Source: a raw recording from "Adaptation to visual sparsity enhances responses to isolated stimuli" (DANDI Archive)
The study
The authors image genetically targeted neurons of the motion-vision pathways in the optic lobe of living, head-fixed flies by two-photon microscopy while the fly views light and dark patterns. They ask whether and how these neurons adapt to stimulus sparsity, that is, whether contrast changes are rare and isolated or dense.

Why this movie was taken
It is one of many recordings across cell types and flies, not chosen for what it shows. Mi1 neurons (ON-pathway medulla cells) of a 2-7-day-old female express GCaMP6f (R19F01 driver; brighter when calcium rises). One optical plane; top, fluorescence; bottom, difference from each pixel's clip median (grey none, white brighter, black dimmer). One minute, starting 12.5 min into a 15 min recording; 195 frames, each averaging 4 raw frames, about 0.31 s apart at the stated 13 frames/s (the file also carries a conflicting rate of 3). Smoothed, background-subtracted, fixed contrast. Stimulus identity and times, and scale, are not recorded. Speckle is photon noise; paired black and white edges may be tissue motion; faint stripes may be stray stimulus light. The picture may be rotated or mirrored.

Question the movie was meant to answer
Does Mi1 calcium change during visual stimulation, and if so where and when in the plane?

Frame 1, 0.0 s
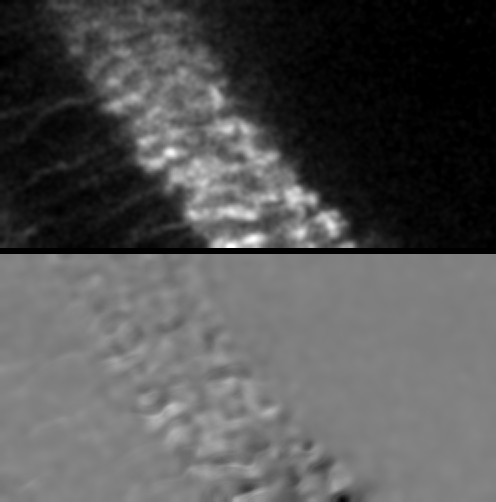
The band is a stretch of medulla neuropil packed with the arbors of Mi1 neurons. From other work, there is one Mi1 per column, so neighbouring cells map neighbouring points in visual space. Photoreceptor signals reach Mi1 largely through lamina cells such as L1, whose glutamate inhibits it, with GABAergic inhibition also shaping its ON response (PMC6845231). Light suppresses L1 and relieves that inhibition, so Mi1 depolarises, calcium enters, and it excites ON-motion cells such as T4. GCaMP6f reports this calcium, lagging and smoothing the voltage. The experiment asks whether these responses appear here, and the wider study whether they adapt to how sparse contrast changes are.

The Mi1 processes form tangled, knobbly tufts across the band, and thin neurites leave one side while the other ends abruptly. The band is probably a terminal layer such as M9/10 with axons arriving from distal layers, although cell-body fibres entering a distal layer would look similar.

All along the band the arbors hold visible resting signal, stronger toward one end, which could reflect expression or depth as much as calcium. A few mid-band arbors sit modestly above their clip median and those at the extreme brighter end slightly below theirs, but many of the differences are paired light-dark edges, as a slight tissue displacement would give. No clear column-wide response is established yet.

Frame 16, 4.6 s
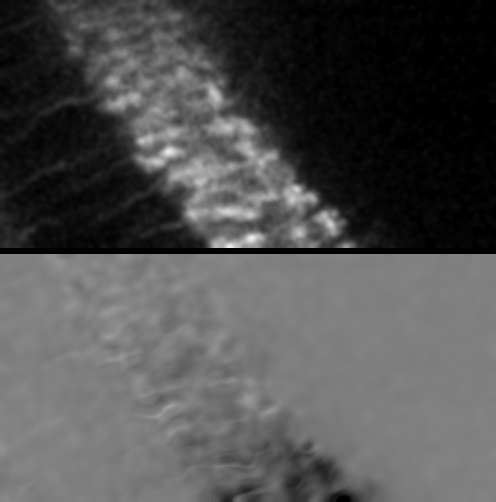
The Mi1 arbors toward the brighter end of the band now change together, possibly because calcium in this group of neighbouring columns is rising and falling. They dip by roughly 10% at 1.2 s, sit slightly above their clip median at 1.5 s, dip again at 2.2-2.5 s, recover by about 3.1 s, then fall from 4.3 s to about 20% below baseline at 4.6 s. The loss is one-signed, is shared by arbors from the neurite side to the abrupt margin, and tapers along the band, so that mid-band arbors lose only about 5% and the dimmer end nothing.

A likely neural cause is local darkening in the part of visual space these columns view: L1 would release more glutamate, inhibit Mi1 and reduce calcium entry. Swings within about a second suit GCaMP6f kinetics. The tissue is almost at its median position and the tufts lose contrast only in proportion to their brightness, with their pattern unchanged, so neither displacement nor loss of focus explains the dips well. Brief shading of the light reaching this end could look the same, because the haze beyond the margin dims too. With no stimulus record, a light response remains unproven.

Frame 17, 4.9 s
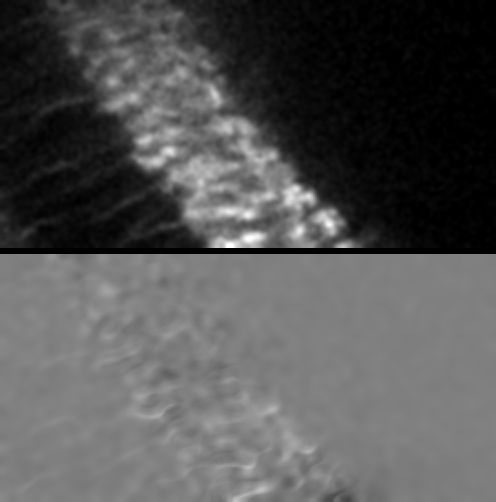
The Mi1 arbors at the brighter end of the band regain nearly all of their signal within one averaged frame (about 0.3 s), possibly because calcium is climbing back in this group of columns. Arbors that were about 20% down at 4.6 s are now near their clip median, and some along the abrupt margin sit slightly above. Only the extreme tip stays slightly dim; it was also the darkest spot before, so a deeper dip still recovering explains it as well as a later start. The fainter mid-band dimming has faded too.

If the visual scene brightened here, L1 would release less glutamate and Mi1 would depolarise and admit calcium. GCaMP6f rises fast enough to follow this. A focus shift reversing itself fits poorly, because the tufts kept the same pattern through the dip and back, and the tissue moved very little. Shading of this end of the field that began and ended abruptly could still look similar. A third dip and recovery at the same end strengthens the case for a repeating local cause, but does not tie it to a stimulus.

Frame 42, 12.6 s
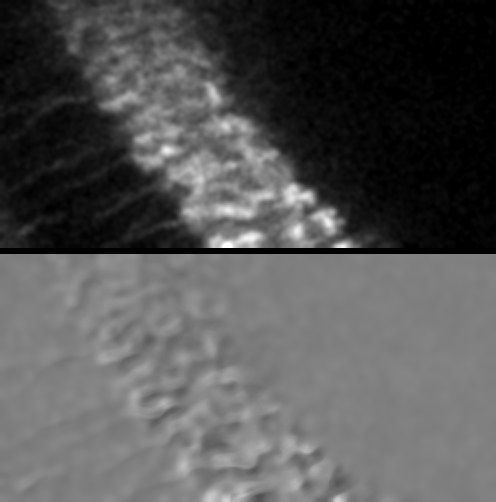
The Mi1 arbors show no sustained, column-wide calcium response over these eight seconds, but those at the brighter end keep flickering. They dip by roughly 10% at 5.8, 8.6 and 10.8-11.1 s, and sit about 5% above their clip median between dips, as at 6.2, 7.4 and 10.2 s. The first two dips recover in about 0.3 s, the last in slightly longer. All are weaker than the dip at 4.6 s, are largest at the tip, and leave the dimmer end unchanged. Calcium may be falling repeatedly in these columns, perhaps as their part of the scene darkens; because the tufts keep their pattern, loss of focus is a poor explanation, but intermittent shading of this end is not excluded.

By 12.6 s tightly paired light and dark edges outline arbors along the whole band, and faint ones follow the neurites, while the arbors keep their pattern. The tissue has therefore probably shifted slightly toward the dimmer end, by less than 2% of the band's width, from brain or body movement, rather than every column changing its calcium. This shift comes after the dips and does not account for them, but a light response remains unproven.

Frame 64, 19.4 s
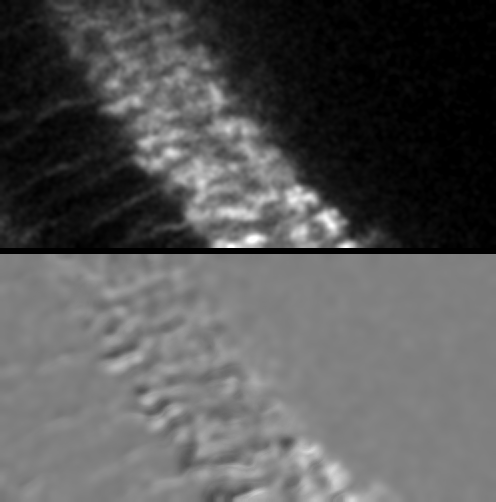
The Mi1 neuropil spends most of this interval displaced toward the dimmer end and then swings back, probably as the brain shifts. From about 13 to 18 s the tufts and neurites sit up to 2% of the band's width toward that end. They pass their median position near 18.5 s and by 19.4 s briefly overshoot toward the brighter end. The tuft arrangement stays recognisable and many arbors carry paired dark and light edges, as displaced bright structures would. A fall or rise in calcium would brighten or dim neurites and arbors, not move them.

One local change has mostly one sign. From about 16.5 s the arbors on the abrupt margin at the brighter end rise, reaching roughly 12% above their clip median and remaining raised at 19.4 s. Calcium may be climbing in those few columns, as it would if their part of the scene brightened. However, arbors at the opposite, dimmer end rise by about 5% over the same period, the inner arbors of the same bright columns hardly change, the haze just beyond the margin brightens too, and tuft details alter slightly. Tissue tilting or moving in depth explains this combination better, leaving a light response unproven.

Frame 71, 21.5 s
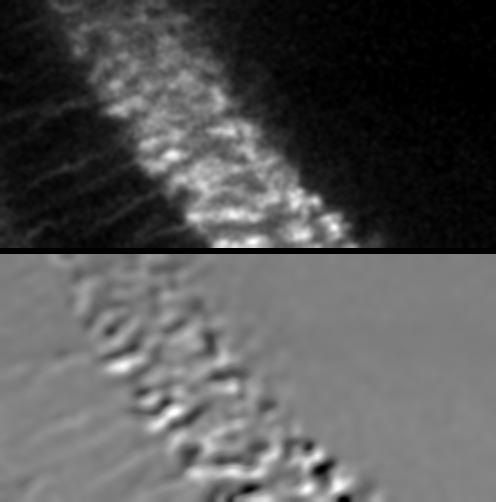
The Mi1 arbors at the abrupt margin of the brighter end stay above their clip median through 20.0 s, weaken by 20.3 s and are closer to it by 20.9 s. Because the paired edges faded while this rise persisted, sideways displacement alone explains it poorly. Raised calcium in these few columns is possible, but arbors at the dimmer end rise and fall over the same second, the faint signal beyond the margin fades as well, and tuft details were slightly altered while the rise lasted. A tilt or depth shift of the tissue, now ending, is therefore the more likely cause.

The whole neuropil then jumps along the band toward its brighter end between 20.9 and 21.2 s and remains displaced at 21.5 s, by about 4% of the band's width, probably through brain or body movement. Tufts throughout the band gain strong dark-light pairs, with light edges mostly toward the brighter end, and neurites gain matching faint ones, without a general one-signed rise. The three parts of the band move by nearly the same amount, so the tissue travels almost as one block. No column-wide visual response is evident.

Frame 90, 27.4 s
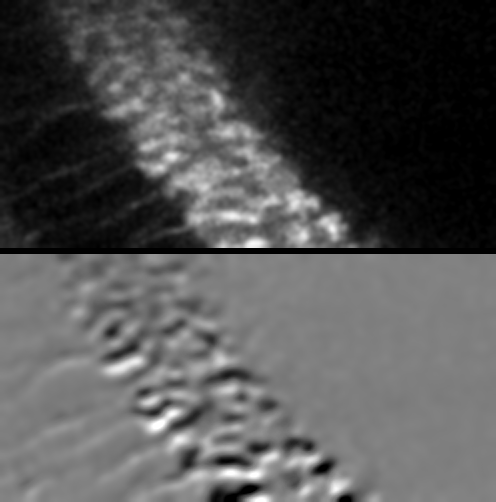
The Mi1 neuropil stays in its new position through 27.4 s instead of springing back, and creeps a little farther the same way. Its displacement grows from about 4% to 5-6% of the band's width by 26.5 s, interrupted by a brief partial relaxation at 25.2 s, while the dark-light pairs along the arbors and the matching light traces of the neurites keep nearly the same arrangement. A held change in how the brain sits, perhaps through sustained muscle contraction or posture, fits this better than pulsation or a passing twitch. Calcium fluctuations would not hold so fixed a pattern.

On top of this, a patch of mid-band arbors that sat about 4% above its clip median fades to near it by 27.4 s, arbors at the dimmer end fall slightly below theirs, and a dark patch on the neurite side of the brighter end enlarges. Calcium may be drifting down modestly in these columns, but the neurite traces also change slightly, so a small further shift or focus drift could do the same. No abrupt, column-wide rise or fall marks a light response.

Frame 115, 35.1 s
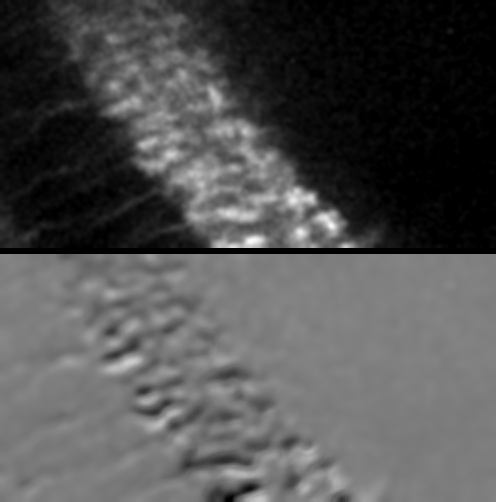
The Mi1 neuropil is tugged and released repeatedly along the band toward its brighter end, so the held position is unstable. The dark-light pairs weaken together along the whole band at 29.8 s, when the displacement halves, partly return at 30.5 s, ease again at 31.1 s, and are strong again by 32.6 s. They ease at 33.2 s, then strengthen to the largest displacement so far at 34.5 s, nearly 6% of the band's width, before dropping sharply to about 2% at 35.1 s. Because both signs grow and shrink together and the arbors keep their pattern, the brain is probably being pulled and relaxing in bouts, perhaps with muscle or body movement. Calcium need not change.

Through this period arbors at the dimmer end sit slightly below their clip median. By 35.1 s some mid-band arbors are slightly dim too, and a few on the abrupt margin at the brighter end sit barely above their median. These departures amount to only a few percent and change with tissue position, so they are weak evidence for calcium. No column-wide light response is evident.

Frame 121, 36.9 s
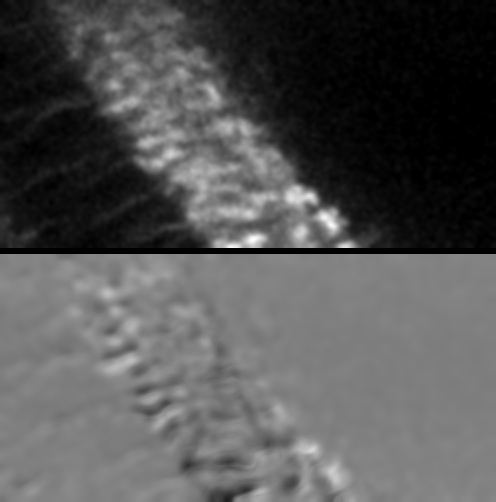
The Mi1 neuropil is still moving, and it now seems to tilt or deform instead of sliding as one block. The dark-light pairs strengthen along the whole band at 35.4 s, so the relaxation at 35.1 s had not finished, then ease over the next second. At 36.9 s they largely fade on the half nearer the abrupt margin but persist on the neurite side. A thin dark line also appears in the half nearer the margin, running along the band across many columns. A brief movement across the band, perhaps from muscle or body motion, explains such a line better than calcium falling in a narrow strip.

Marginal arbors at the brighter end and arbors at the dimmer end both rise to about 6% above their clip median, while inner arbors near the brighter end sit slightly below theirs. Calcium may be climbing at the two ends. However, the tuft pattern departs clearly from its usual form here, especially at the dimmer end, and a ring-like tuft at the brighter end becomes more solid, so a different depth is probably being sampled. The same pairing of raised ends occurred around 17-20 s, which favours a tilt both times. A light response remains unproven.

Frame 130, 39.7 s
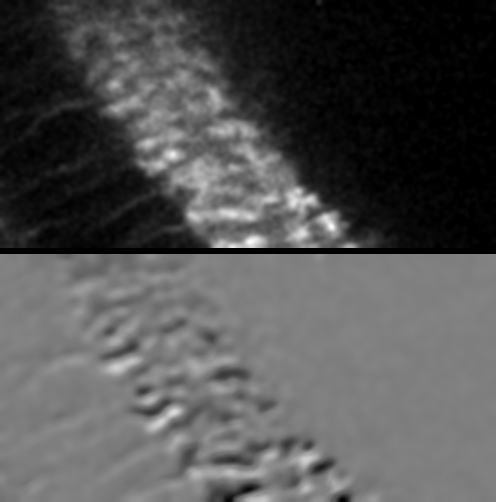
The Mi1 neuropil partly returns toward the displaced position it held around 21-27 s, so the deformation at 36.9 s was brief. The dark line in the half nearer the abrupt margin breaks up by 37.8 s. From 38.2 to 39.4 s, dark-light pairs rebuild across that half, with light edges again mostly toward the brighter end, and the neurite traces sharpen by 39.7 s. The displacement is then only about half as large as before, roughly 2-3% of the band's width. The brain probably tilted or bent for a second or two, then settled part of the way back.

The marginal arbors at the brighter end lose their one-signed rise over the same period and end as paired edges, while the solid tuft becomes ring-like again and the tuft pattern recovers. Arbors at the opposite end lose a similar rise and finish slightly below their clip median. Calcium could have fallen at both ends, but recovery of shape together with position favours a depth change, which weakens the calcium reading of the 36.9 s rise. No column-wide light response is evident.

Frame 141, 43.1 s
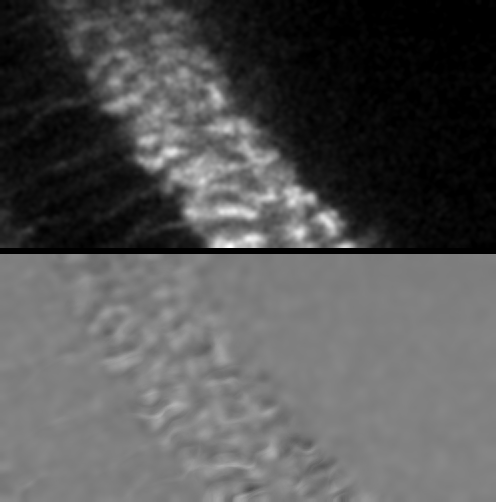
The Mi1 neuropil slides back close to its median position, so the posture it regained at 39.7 s was again temporary. The dark-light pairs stay strong through 41.2 s, drop sharply by 41.8 s, then fade more gradually until little remains at 43.1 s. The neurite traces weaken with them while the tufts keep their pattern, as expected if the brain relaxes in a quick step followed by slower creep, perhaps after muscle or body movement ends. Calcium need not change.

With the displacement mostly gone, many arbors along the neurite side and mid-band sit slightly above their clip median, while a few on the abrupt margin toward the brighter end remain dim. Calcium may be modestly raised across these columns. However, the excess follows fine outlines of individual tufts, which also look crisper, so a better-focused depth or steadier tissue explains it at least as well. No abrupt column-wide light response is evident.

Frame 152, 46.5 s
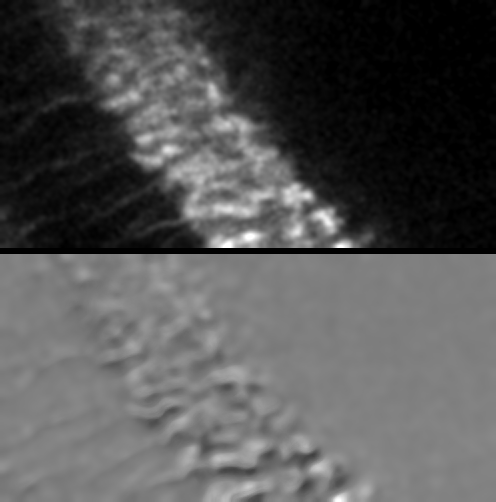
The Mi1 neuropil comes close to its median position at 43.7 s, then moves past it the other way, so the relaxation in my last note was not its end point. At 44.3 s arbors on the abrupt margin toward the brighter end darken on their outer side and lighten inward, as if the tissue first moved toward the neurite side. From 45.2 to 46.5 s dark-light pairs build along the band and neurites, now with light edges mostly toward the dimmer end, opposite to 21-41 s. The brain is probably still being pulled or relaxing after movement; calcium changes would not reverse edges on arbors and neurites together.

A spot at the extreme tip of the brighter end is clearly above its clip median by 46.5 s. Calcium may be rising there, but signal just beyond the margin also returns, favouring tissue entering the plane, as before. No column-wide light response is evident.

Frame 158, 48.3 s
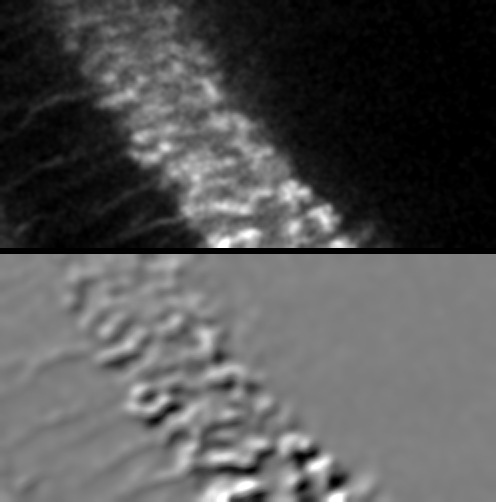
The Mi1 neuropil holds its reversed displacement for about 1.5 s, with only small wavering, then jumps further the same way between 48.0 and 48.3 s. Tufts along the whole band suddenly gain strong dark-light pairs, with light edges toward the dimmer end and the neurite side and dark ones opposite, and the neurites gain fainter matching pairs. The arbors keep their pattern, so the brain has probably been tugged obliquely by a quick muscle or body movement. This step resembles the one at 20.9-21.2 s but runs roughly the opposite way, which suggests that abrupt displacements recur in this fly and are not a single slow drift.

The raised spot at the extreme tip persists, but it now sits among equally strong dark edges, so displacement can account for much of it. Calcium could still be varying beneath this movement, though no one-signed rise or fall spreads across the columns, and a light response remains unproven.

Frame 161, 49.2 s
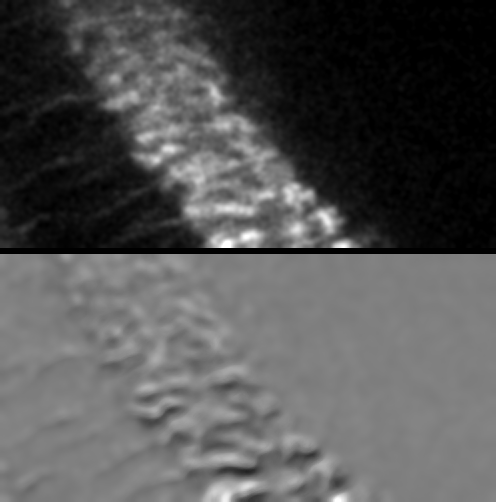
The Mi1 neuropil recoils from the tug at 48.3 s, so that jump was a brief twitch and not a lasting step like the one at 21 s. Most of the recoil is over by 48.6 s, when dark-light pairs weaken along the whole band. They strengthen slightly mid-band at 48.9 s, and the tufts end shifted back toward the abrupt margin at 49.2 s. A short muscle contraction followed by elastic recoil of the brain would suit this speed.

The remaining pairs still have light edges toward the dimmer end, so the sideways part of the pull has largely reversed while some displacement along the band persists. Pairs are faint at the dimmer end but clear mid-band and beyond, suggesting the tissue is also slightly rotated or stretched.

Arbors at the extreme brighter end keep spots above their clip median. Calcium may be raised there, but dark edges beside them keep displacement plausible. No column-wide light response is evident.

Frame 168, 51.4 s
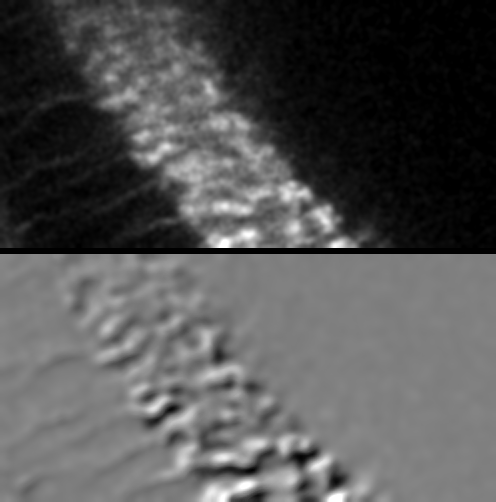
The Mi1 neuropil is pulled obliquely again, about three seconds after the tug at 48.3 s. Until 50.8 s it largely holds its residual displacement along the band, with only slight easing at 49.5 s. Dark-light pairs then strengthen sharply at 51.1 s and further at 51.4 s, with light edges toward the dimmer end and the neurite side and dark ones toward the abrupt margin. The tufts shift the same way in the fluorescence and keep their pattern. Arbors at the dimmer end, which barely showed pairs at 49.2 s, now join in, so the pull reaches the whole band.

The repeated direction suggests the same source, probably a muscle or body movement acting on the brain, building here over two averaged frames.

Spots at the extreme brighter end stay above their clip median, but adjacent dark edges and returning signal beyond the margin favour displacement or tilt over rising calcium. No column-wide light response is evident.

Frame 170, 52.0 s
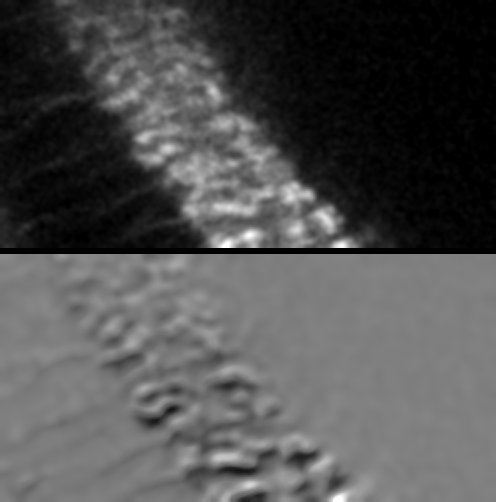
The Mi1 neuropil recoils from the pull at 51.4 s within about 0.6 s, much as it did after the tug at 48.3 s. Dark-light pairs weaken along most of the band at 51.7 s, and by 52.0 s the tufts have moved back toward the abrupt margin with their pattern intact. The remaining pairs still have light edges toward the dimmer end, so again the sideways part of the pull reverses while displacement along the band persists. A brief muscle contraction followed by elastic recoil, repeated about three seconds later, would probably explain both episodes.

A different change also begins. By 52.0 s mid-band arbors have lost about 6% of their signal, with smaller losses elsewhere, and the thin neurites running to those columns have already faded by a similar or larger fraction. Calcium may be starting to fall in this group of columns. The loss does not match the recoil, since the tufts keep their pattern and sideways motion should give both signs, but shading of this part of the field is possible too. The spot at the extreme tip of the brighter end persists through the recoil, which sideways motion alone explains poorly. No column-wide light response is established yet.

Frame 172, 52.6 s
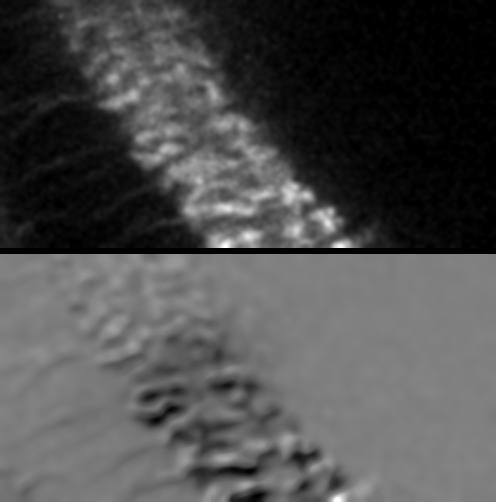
Mi1 arbors in a mid-band group of columns grow dimmer over about 0.6 s, probably because their calcium is falling or because light to this region is briefly blocked. The loss deepens from about 6% at 52.0 s to 14-18% in the mid-band tufts at 52.6 s, and reaches roughly 10% toward the brighter end, where it starts a fraction of a second later. Dark edges deepen, many of their light partners weaken, and a diffuse dim patch fills the spaces between tufts. Arbors toward the dimmer end stay within a few percent of their clip median, so the dimming is not shared by every column.

If this part of the visual scene darkened, stronger L1 inhibition could reduce Mi1 calcium entry, and GCaMP6f could follow at this speed. The dimming begins just after the tug and recoil, and the tissue shifts slightly again toward the neurite side. Yet the tufts keep their pattern and lose contrast only in step with their brightness, so settling out of focus is an unlikely cause. The neurites of these columns fade as well, as calcium falling through whole cells would allow, but so would shading. A light response remains unproven.

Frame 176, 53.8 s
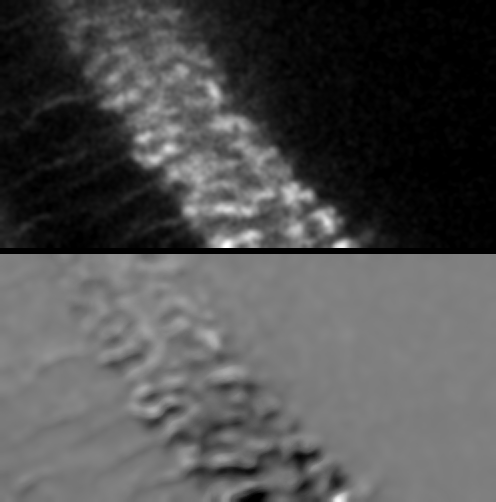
Mi1 calcium probably falls and starts to recover across a large group of neighbouring columns, and the change travels along the band. The dimming deepens to about 20% in mid-band at 52.9-53.2 s, spanning the tufts from the neurite side to the abrupt margin and extending to the brighter end. It stops at a fairly clear border that runs roughly parallel to the neurites and so to the columns, beyond which arbors at the dimmer end stay near their clip median. Recovery starts at that border: columns beside it have regained half their loss by 53.5 s, while those at the brighter end reach their minimum then and are still well down at 53.8 s.

A one-signed dip with a column-aligned border and an orderly delay of about half a second along the band fits a dark feature crossing visual space; stimulating L1 is known to lower Mi1 calcium (PMC6079023). The tufts keep their pattern and lose contrast in proportion to brightness, so a tilt out of focus is unlikely. However, the loss is unusually even from tuft to tuft, and the neurites and the haze beyond the margin fade too, so something passing through the light path could imitate it. A light response remains unproven.

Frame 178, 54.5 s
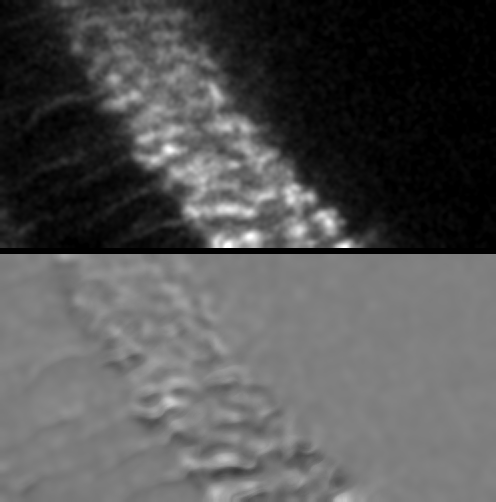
Mi1 calcium probably finishes recovering, first in the mid-band columns and then toward the brighter end, completing the dip that swept along the band. At 54.2 s the diffuse mid-band dimming has mostly lifted, while the paired edges around the neighbouring neurite-side tuft hardly change, so this step is hard to blame on sideways movement. The arbors toward the brighter end, including those on the abrupt margin, are still about 5% down then and are almost back by 54.5 s. The neurites regain their contrast over the same frames. A bright edge sweeping across visual space, relieving L1 inhibition of one column group after another, could produce this order.

The tissue shifts slightly toward the abrupt margin at 54.5 s, giving the dimmer end a dark rim on its neurite side, and the ring-like tuft at the brighter end becomes more solid. These small changes come after most of the recovery and do not explain its order. A shadow leaving the light path in the same direction would, so the dip and recovery remain the best candidate for activity, but without stimulus times a light response stays unproven.

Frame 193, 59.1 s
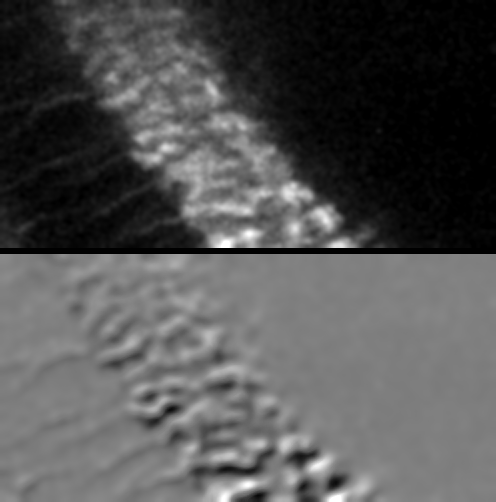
The Mi1 neuropil is being drawn once more toward the dimmer end and slightly toward the neurite side, but slowly this time. Dark-light pairs are already clearer at 55.4 s, ease through 56.0 and 56.6 s, then build steadily along the band from 57.5 to 59.1 s. Light edges again face the dimmer end, and the neurites gain matching faint pairs. The direction repeats that of the tugs at 48 and 51 s, so the same kind of body or muscle movement is probably acting, here as a sustained pull or slow drift instead of a twitch.

A mid-band patch looks faintly dim around 56.0-56.6 s, but it is weaker and less sharply bordered than the dip at 53.2 s, so it adds little to that candidate calcium event. At the brighter end, the solid tuft opens into a ring again and signal beyond the margin strengthens, suggesting a depth change too. No column-wide rise or fall accompanies the movement, and a light response remains unproven.

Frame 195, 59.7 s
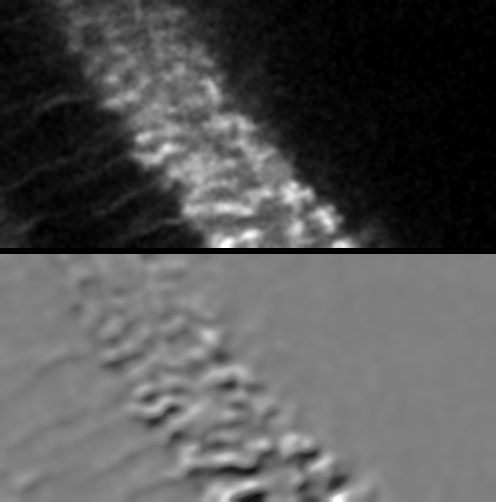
The Mi1 neuropil stops drifting and largely holds its displaced position as the recording ends. Dark-light pairs keep their direction along the band, with light edges still toward the dimmer end, but ease slightly by 59.7 s, most visibly there and mid-band. The slow pull noted at 59.1 s has probably plateaued and begun to relax. The ring-like tuft at the brighter end partly fills in as signal beyond the margin weakens, which again suggests a small depth change.

One marginal arbor between mid-band and the dimmer end stays above its clip median while its neighbours' edges soften. Its calcium may be raised, but the dark patch beside it leaves displacement possible.

No column-wide light response appears. Over the minute, movement explains most changes. The dip of about 20% that swept from mid-band toward the brighter end at 52-54 s remains the best candidate for Mi1 calcium activity, followed by the brief repeated dips at the brighter end before 11.5 s; movement and focus explain both poorly, though passing shadows could imitate them. Without stimulus times neither can be called visual, nor can adaptation be judged.

